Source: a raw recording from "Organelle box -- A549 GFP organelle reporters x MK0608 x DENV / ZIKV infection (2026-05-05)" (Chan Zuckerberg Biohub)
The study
Live human lung adenocarcinoma A549 cells, each well carrying one GFP organelle marker and one mCherry virus reporter, are filmed with or without dengue or Zika virus, and with MK-0608 (an inhibitor of viral genome replication) or DMSO vehicle.

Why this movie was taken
It is one field of an uninfected well given 30 µM MK-0608, a no-virus control for the drug; the companion well C2 has DMSO. Top left: GFP-TOMM20 (mitochondrial outer membrane), maximum projection that may not span the whole cell depth. Top right: label-free phase, one plane. Bottom left: mCherry pAL40, a dengue infection sensor; from general knowledge, such sensors are anchored in the endoplasmic reticulum and move to the nucleus when cut by viral protease. Bottom right: merge, GFP green, mCherry magenta. Spinning-disk confocal, 0.353 µm per pixel, four frames at 0, 6, 12 and 18 h after the first frame; drug timing is not stated. Cells may move, divide or detach unseen between frames. Fluorescence has gamma 0.7 and fixed contrast, and bright parts may saturate; bleaching, drift and focus are uncorrected. Fields of one well may overlap and are not independent replicates.

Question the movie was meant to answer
Without virus but with MK-0608, what do the mitochondria, the sensor signal and the cells look like over 18 h, and does anything change?

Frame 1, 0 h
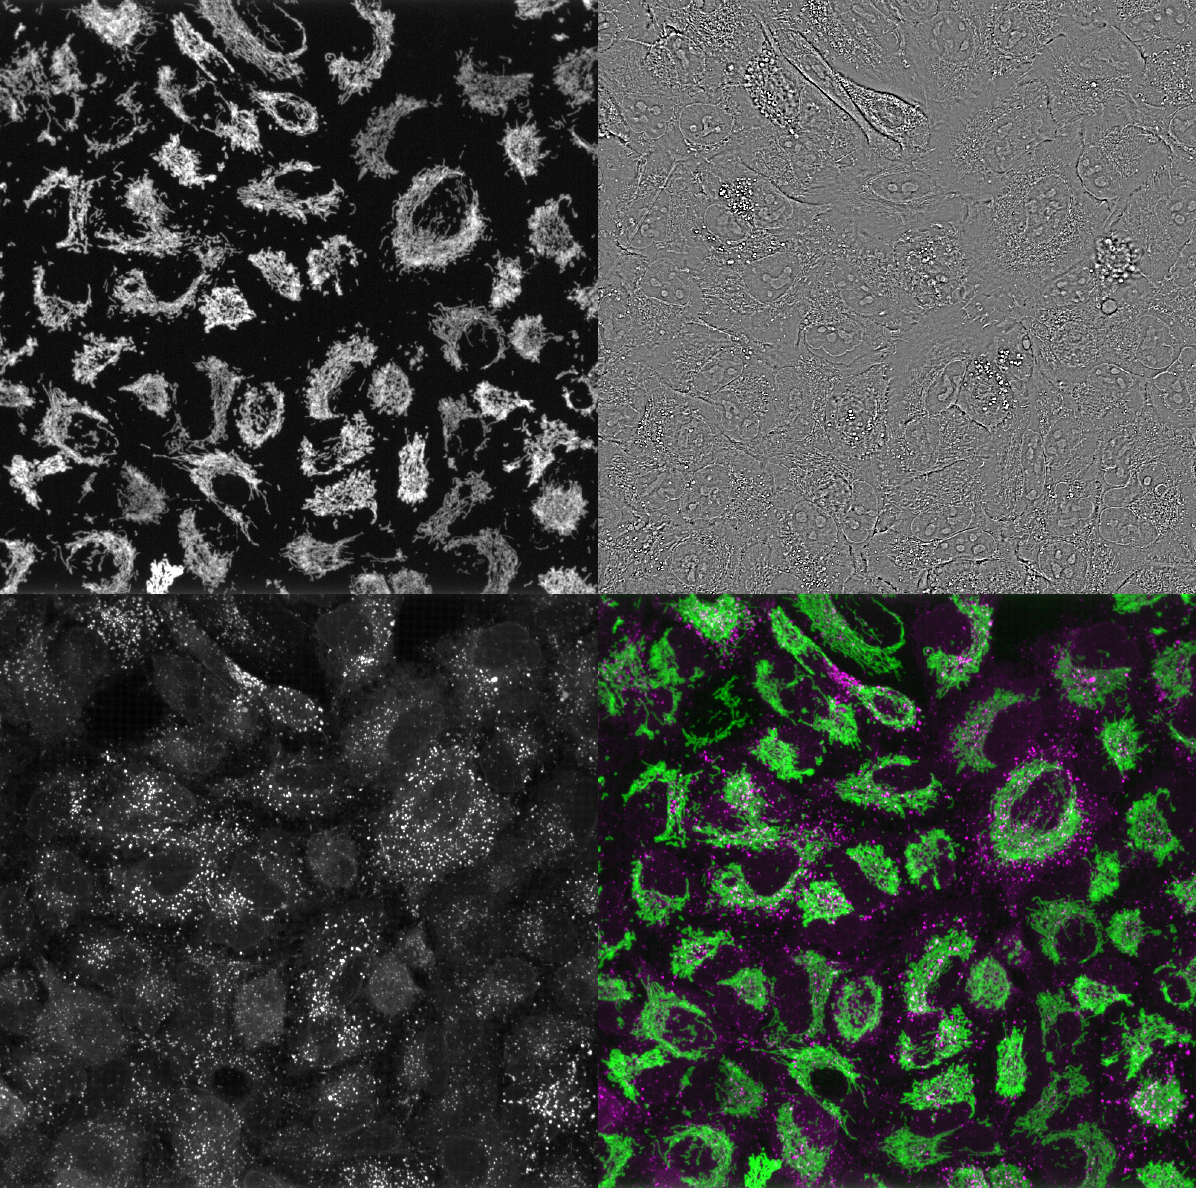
These A549 cells form a nearly continuous epithelial sheet, and each cell makes its ATP partly in a mitochondrial network that motors spread along microtubules and that fusion and fission keep remodelling. TOMM20, part of the outer-membrane import machinery, outlines that network. The dengue sensor should stay on ER membranes unless viral protease frees its mCherry to enter the nucleus; with no virus here, it has no known cutter. MK-0608 is an adenosine analogue that, once phosphorylated, blocks viral RNA polymerases. Related 2'-C-methyl nucleosides can also be used by mitochondrial RNA polymerase, so mitochondria are a sensible place to look for off-target harm.

At this point most cells look healthy: they are spread, with clear nuclei and nucleoli in phase, and their mitochondria form dense threads in caps or rings around the nucleus, with few isolated fragments. One very large cell has a wide mitochondrial ring, and one cell at the lower edge is much brighter and clumped, perhaps from high expression or stress. A few granular clusters may be vacuolated or dying cells. The sensor is dim and diffuse with many cytoplasmic puncta, possibly lysosomes holding acid-stable mCherry, and no nuclei stand out convincingly. Because drug timing is unknown, this is not necessarily a pre-drug baseline.

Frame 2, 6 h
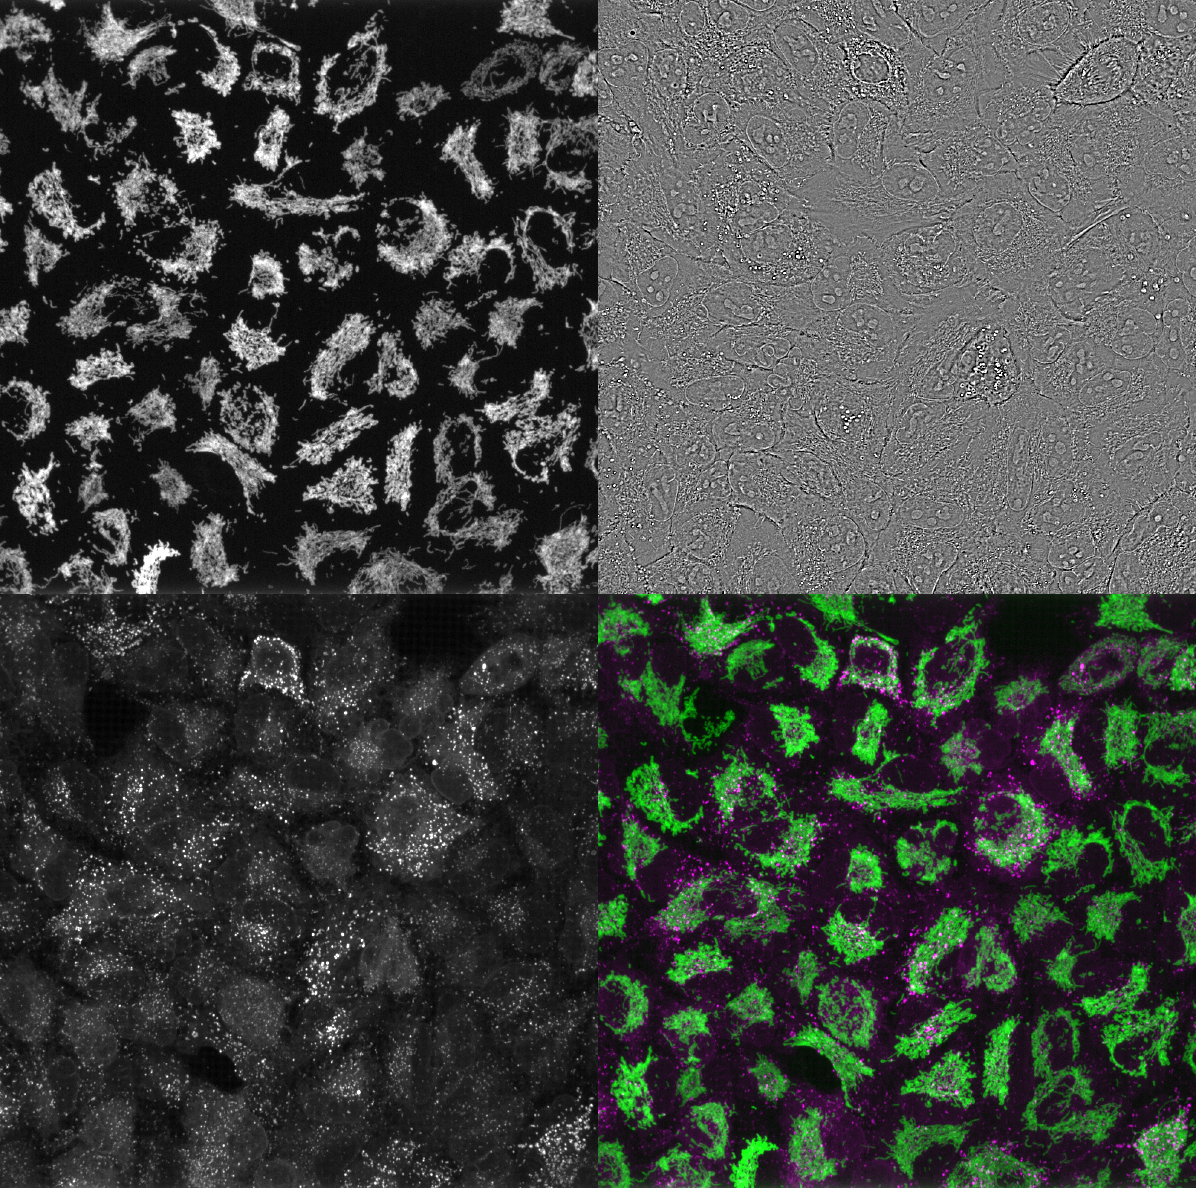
The sheet keeps rearranging and proliferating while its mitochondria stay networked. One cell toward the upper right is dividing: it has drawn up its margins and left retraction fibres on the substrate, its nuclear outline is gone, and two comb-like chromosome masses face each other, each a dark patch in the sensor signal because condensed chromatin excludes it. That is probably anaphase, and its mitochondria form a ring around the separating chromosomes. Cell division therefore continues in this well.

Elsewhere the cells crawl and change shape, and each network is reshaped with its cell. The wide-ringed cell seems to have contracted, as a more compact, lopsided network now lies there with the same heavy load of sensor puncta, though its identity is not certain. The threads show no sheet-wide fragmentation, swelling or clear loss of TOMM20. Because TOMM20 is nuclear-encoded, this cannot exclude slow harm to mitochondrial transcription or respiration.

A very bright cell is still at the lower border with threadlike mitochondria, making high expression likelier than acute stress, but the border cuts it off, so its change of shape may only reflect more of it entering view. One dense granular cluster persists, but two others are gone from their sites, perhaps detached, cleared or moved. A few cells carry dense sensor puncta, including a compact cell that may be the earlier spindle-shaped one after retraction. No convincing nuclear accumulation has appeared, as expected without viral protease.

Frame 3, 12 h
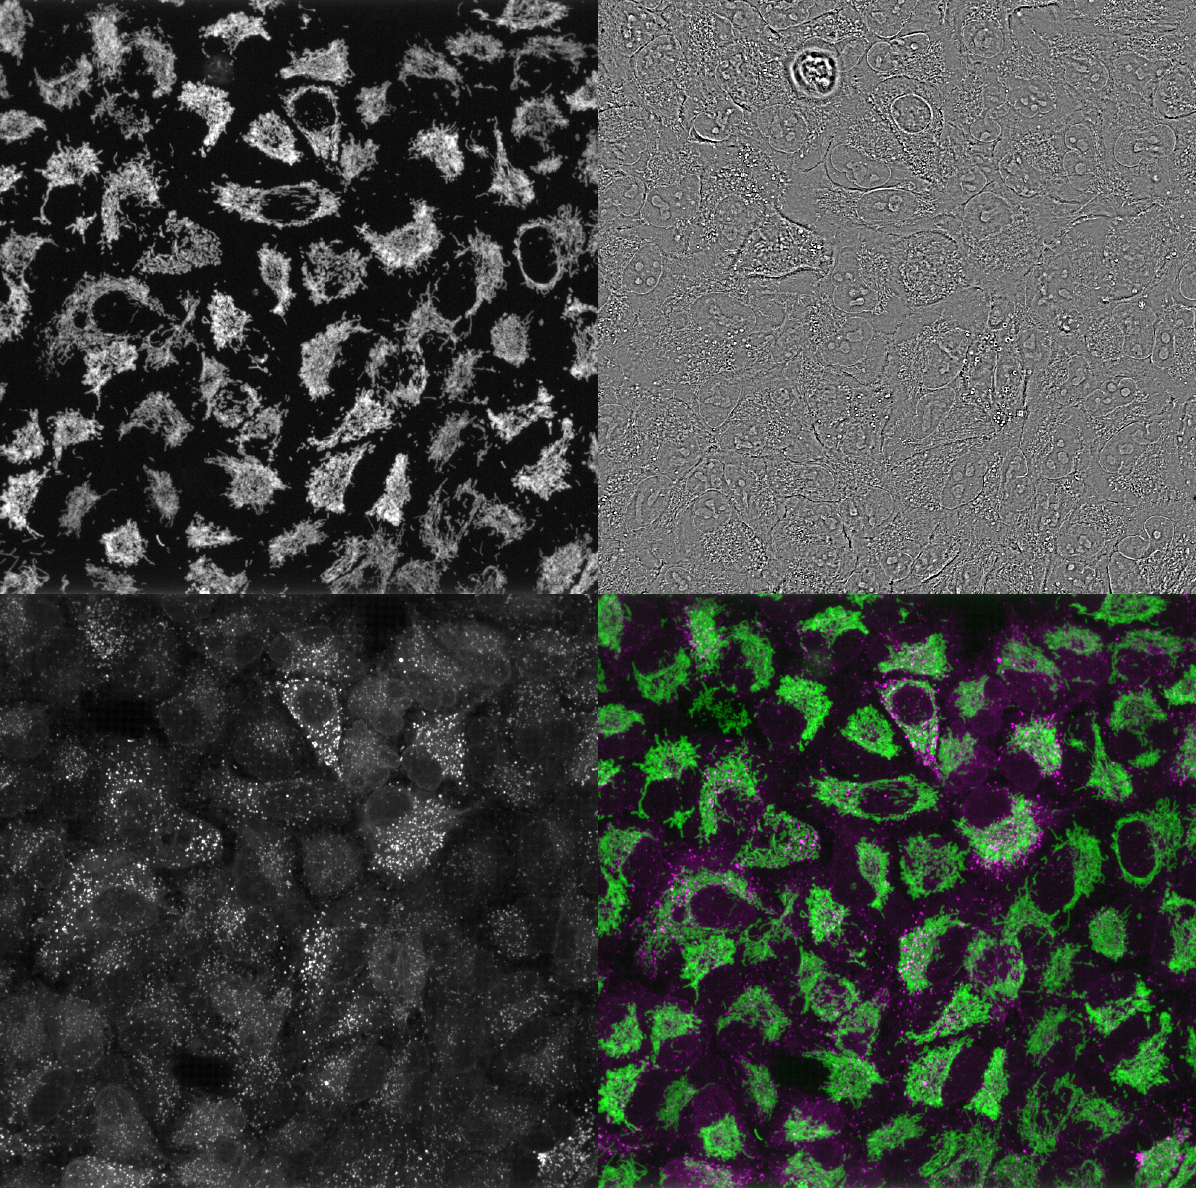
The sheet stays alive, motile and dividing. A triangular cell left of centre is probably in anaphase: its nuclear outline is gone, and two dark chromosome masses are separated by a bright strip of sensor-bearing membrane. Its mitochondria are short, separate pieces, unlike its neighbours' threads. Mitotic kinases normally cut the network this way so that both daughters inherit mitochondria [PMC8595210], so this local fragmentation is not a sign of drug harm. The interphase cells remain threadlike, without general fragmentation or loss of TOMM20. Networks reshape as cells move and spread: the elongated cell in the upper centre now has an open spindle of mitochondria around its nucleus, and a large cell lower to its left carries a broad arc.

The vesicle-rich cluster right of centre has spread out rather than cleared, with about as many granules as 6 h ago. They now lie around a straight boundary between two apposed mitochondrial arcs, so two cells, possibly sisters, may share them.

A rounded, lumpy cell with only a faint TOMM20 haze now sits near the upper edge, probably above the imaged depth. It may have rounded up there or drifted in; dying is likelier than mitosis, which is not excluded. The very bright cell has mostly left view, leaving a bright remnant at the border.

Sensor puncta remain cytoplasmic: in the strongly marked upper-centre cell the diffuse signal over the nucleus is about half that around it. One cell at upper left has TOMM20 threads but no visible sensor, and one at lower centre shows neither marker, so neither could report protease activity.

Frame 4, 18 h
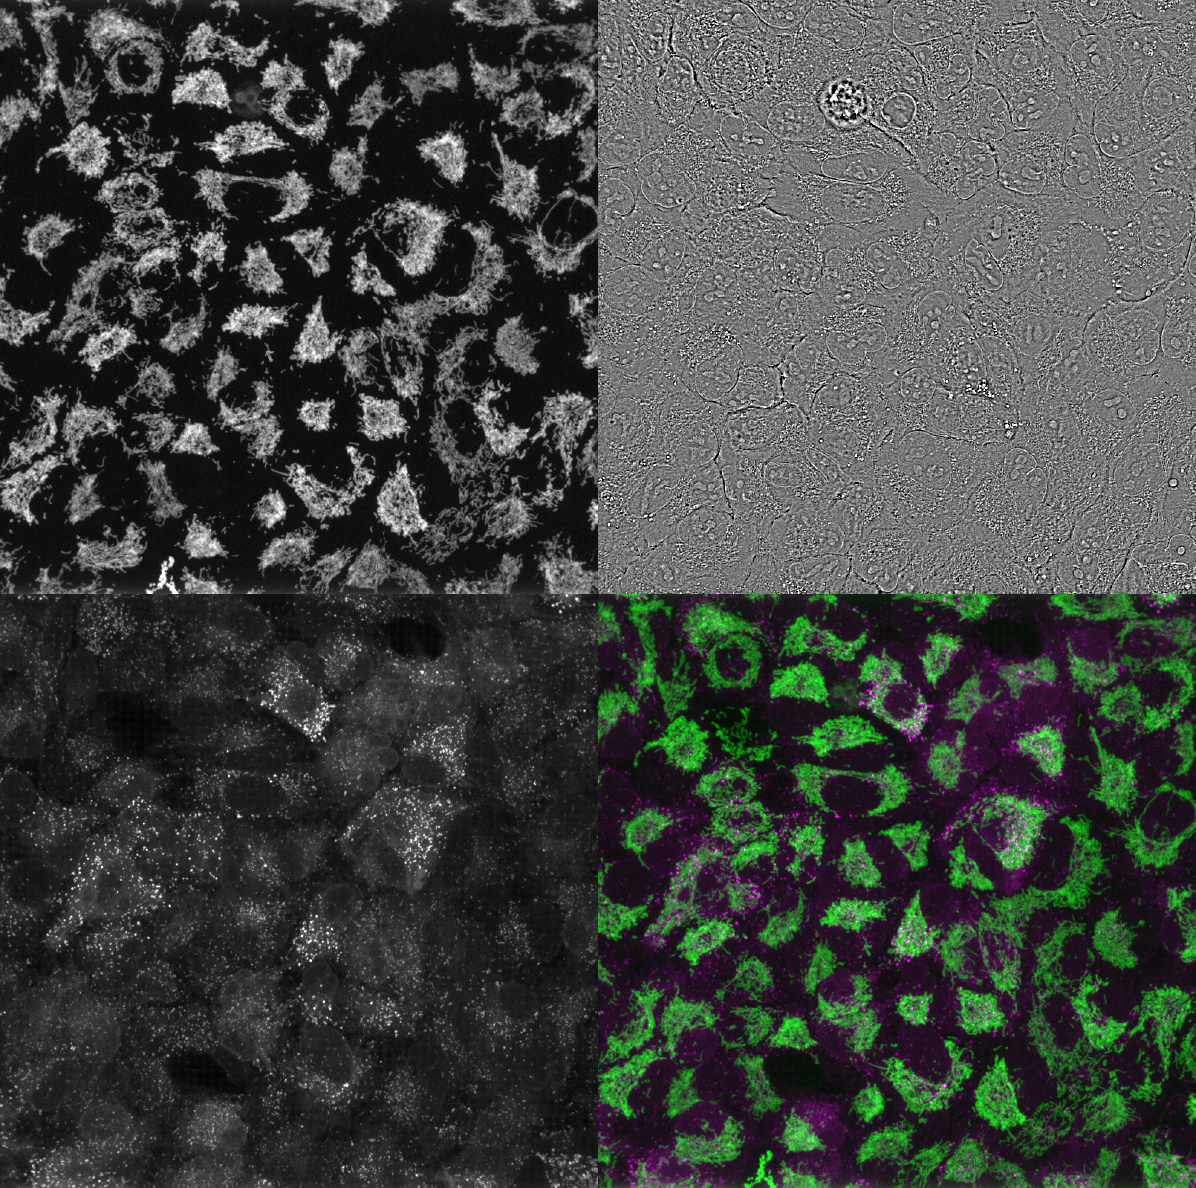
After 18 h the sheet remains alive and motile, with no general mitochondrial fragmentation, swelling or TOMM20 loss. Close to where the anaphase cell lay, two abutting cells now carry complete rings of threadlike mitochondria; they may be its daughters with their networks rejoined, though their identity is not certain. The cells still redeploy their networks: the elongated upper-centre cell now holds mitochondria in two caps joined by a thin bridge past its nucleus, and a cell right of centre has a broad, open network with well-separated threads. Motor transport and cell spreading probably explain this better than toxicity, because neighbouring cells keep dense networks.

The rounded cell stays lumpy, with only a TOMM20 haze. If it is the same cell, 6 h of rounding makes ordinary mitosis unlikely and dying or detachment likelier. A very bright, clumped process at the lower border could belong to the earlier bright cell, whose fate remains uncertain.

The strongly marked upper-centre cell keeps its sensor puncta on opposite sides of its nucleus, and the diffuse signal over that nucleus is still about half that around it. Across the field the puncta have dimmed by about 40% since the first frame without becoming fewer. Two DMSO fields dim by about a third, so bleaching or sensor turnover is likelier than a drug effect. Nothing suggests sensor cleavage or overt drug harm, but excluding subtler effects needs respiration or mitochondrial RNA measurements.

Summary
Microtubule motors, fusion and fission shape the mitochondrial network of each A549 cell, while the dengue sensor should stay outside the nucleus unless viral protease cuts it. At 0 h the cells form a nearly continuous sheet with threadlike TOMM20 caps and rings around their nuclei. By 6 h they have crawled and changed shape, one cell is in probable anaphase, and the large ringed cell probably holds a more compact, lopsided network. At 12 h another cell is in probable anaphase with its mitochondria in short pieces, and the upper-centre cell has an open spindle of mitochondria, which by 18 h forms two caps joined by a thin bridge. Interphase networks stay threadlike, from dense to open. A rounded cell is present at 12 h, and one like it, still lumpy, lies nearby at 18 h, probably dying or detaching. Sensor signal remains diffuse with cytoplasmic puncta, which dim but do not become fewer, without convincing nuclear accumulation. With intervals of 6 h, most divisions, deaths and arrivals go unseen, so identities are often uncertain.

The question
Partly answered. All four frames show a living, motile sheet with threadlike interphase mitochondria and no general fragmentation, swelling or clear TOMM20 loss, and cells enter division. The sensor keeps its mainly cytoplasmic pattern; in the most strongly marked cell, the diffuse signal over the nucleus is about half that around it at 12 and 18 h. Two DMSO fields and a second drug field look alike in these respects: threads persist, TOMM20 brightness within them falls by about a tenth or less and sensor puncta dim by 20 to 40% in every field, while the area covered by mitochondria grows. DMSO cells also divide, and some hold many vesicles or round up. There is thus no overt harm here, but drug timing is unknown, fields start at different densities, and one well per condition cannot exclude small effects. TOMM20 shape does not report respiration or mitochondrial transcription. A related analogue, 2'-C-methyladenosine, blocked mitochondrial transcription in liver-derived cells at 50 µM or more over one to three days [PMC3499576].

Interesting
1. A probable single large cell, right of upper centre, carries mitochondria and sensor puncta spread around its nucleus at 0 h. Both are lopsided by 6 h, most one-sided at 12 h, and partly spread again by 18 h. A shifting microtubule centre could reposition both. Moderate confidence in the pattern, low in the cause. Test: centrosome and lysosome labels, minute-scale imaging and nocodazole.

2. A cell at upper left keeps a sparse TOMM20 network but no visible sensor in all frames, and a lower-centre cell shows neither marker. They may have silenced or never received the reporters, and would then miss infection. Confident of the low signal, fairly confident of identity. Test: mCherry antibody or reporter DNA per cell, and infection with viral antigen staining.

3. The vesicle-rich cell right of centre keeps its granule number from 6 to 12 h but spreads them around a boundary between two cells, then shows about 40% fewer by 18 h. Sharing between sisters, then digestion or expulsion, could explain this. Low confidence, since no division of this cell was seen and cells could have been replaced. Test: lysosome and lipid dyes and frequent imaging, with and without drug.

